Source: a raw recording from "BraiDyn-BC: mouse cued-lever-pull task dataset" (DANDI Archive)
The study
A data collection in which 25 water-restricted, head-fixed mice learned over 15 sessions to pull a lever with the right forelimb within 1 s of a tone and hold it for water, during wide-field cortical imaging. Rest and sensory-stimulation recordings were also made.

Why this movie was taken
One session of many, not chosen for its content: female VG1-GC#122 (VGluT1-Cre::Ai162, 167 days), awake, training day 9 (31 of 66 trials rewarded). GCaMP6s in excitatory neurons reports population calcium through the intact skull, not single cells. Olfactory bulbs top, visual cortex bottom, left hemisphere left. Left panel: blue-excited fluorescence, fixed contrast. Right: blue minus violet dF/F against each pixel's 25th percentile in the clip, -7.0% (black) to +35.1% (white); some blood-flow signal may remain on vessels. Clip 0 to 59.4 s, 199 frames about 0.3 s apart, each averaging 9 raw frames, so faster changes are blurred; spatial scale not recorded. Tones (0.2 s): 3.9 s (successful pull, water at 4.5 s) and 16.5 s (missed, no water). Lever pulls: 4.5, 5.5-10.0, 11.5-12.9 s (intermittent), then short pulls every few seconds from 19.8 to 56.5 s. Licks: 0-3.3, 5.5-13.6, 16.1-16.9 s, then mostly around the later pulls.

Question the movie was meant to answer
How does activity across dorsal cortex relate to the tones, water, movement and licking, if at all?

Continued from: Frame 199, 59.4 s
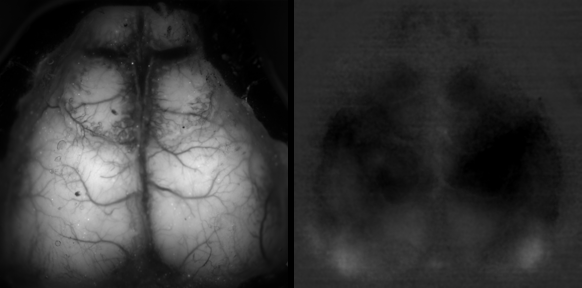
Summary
Excitatory neurons of dorsal cortex work through callosal and thalamocortical loops, so activity is largely bilateral, yet limb, frontal-lateral and visual areas can separate. From 0 to 13.8 s, during licking and pulling, paired limb somatosensory patches were usually active, joined briefly by a frontal-lateral arc at 5.7-6.3 s. Near stillness at 15.0 and 19.2 s this nearly inverted, with limb areas quiet and medial and posterior cortex active. A pull-free burst at 15.3 s spared the limb centres.

From 25.5 s, cortex-wide or frontal-lateral bursts of 20-35% recurred every 2-8 s (25.5, 28.8, 31.2, 34.2, 42.0, 45.6, 48.3, 51.0, 56.1 and 58.2 s). All but the last fell within one 0.3 s sample of a pull onset, and several began to build before it. Many left limb-area activity that outlasted the rest, often on the right, then olfactory bulb activity (35.1, 49.2 s) and a sensorimotor trough in which visual areas often stayed active. Visual cortex fired its own burst at 52.2 s, with no pull or lick. Preparation, movement feedback, arousal and recurrent excitation may all shape this cycle; residual blood signal may exaggerate its extremes.

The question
The movie answers this partly for movement, and not for water. Limb-area calcium rose and fell with recorded body movement across the clip (rank correlation about 0.8 over 2 s bins; 0.73-0.80 for limb spots in four other clips, two of them from this mouse). Frontal and lateral calcium did not follow it here, but burst at pull onset: nine of the last 13 pulls had a strong burst, more than chance alignment predicts. The pulls at 37.5, 39.4, 40.5 and 53.8 s did not, nor did the earlier long pulls, and the 15.3 and 58.2 s bursts had no pull or lick. Licks start with or just after most pulls, so their effects are mixed; at 34.2 s the burst came before the licks. The 3.9 s tone brought no visible rise; at 16.5 s limb activity was already rising after licking began. High activity near 5 s mixes pull and water. Left limb cortex led slightly during several pulls (7.2-10, 19.8-20.7, 37.8-38.4 s), opposite the working limb, but the right led at other pulls and often afterwards (23.1, 46.5, 55.2 s). Two tones, one reward and 0.3 s sampling cannot separate causes.

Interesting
1. The olfactory bulbs were usually near or below baseline as cortical bursts built and became active about a second later, as they faded (29.7, 35.1, 49.2 s). Sniffing after movement could drive them. I am fairly sure of the order, unsure of the cause. Record breathing and face video, then block airflow through the nostrils.

2. The two strong pull-free bursts (15.3 and 58.2 s) spared the limb centres, while most pull bursts recruited them, to 20% or more at several pulls. Body feedback during pulls could explain this, or local inhibition between them; 31.2 and 48.3 s are partial exceptions. I am moderately sure of the pattern, from two pull-free cases. Track all limbs, compare passive limb movement, and image inhibitory neurons.

3. The bursts may be partly abnormal synchrony. Such events occur in some GCaMP6 lines at similar rates, mostly in anterolateral cortex, but were rare with this Cre driver, and this reporter was not tested (PMC5604087). Other sessions of this mouse show similar bursts, some without pulls, whereas in clips of two other mice of the same line frontal-lateral cortex stayed below about 10%. The 52.2 s visual burst is less typical and could be visual input or a blink. I am confident the bursts occurred, unsure what they are. Film the eyes and record field potentials in this line and littermates without GCaMP.

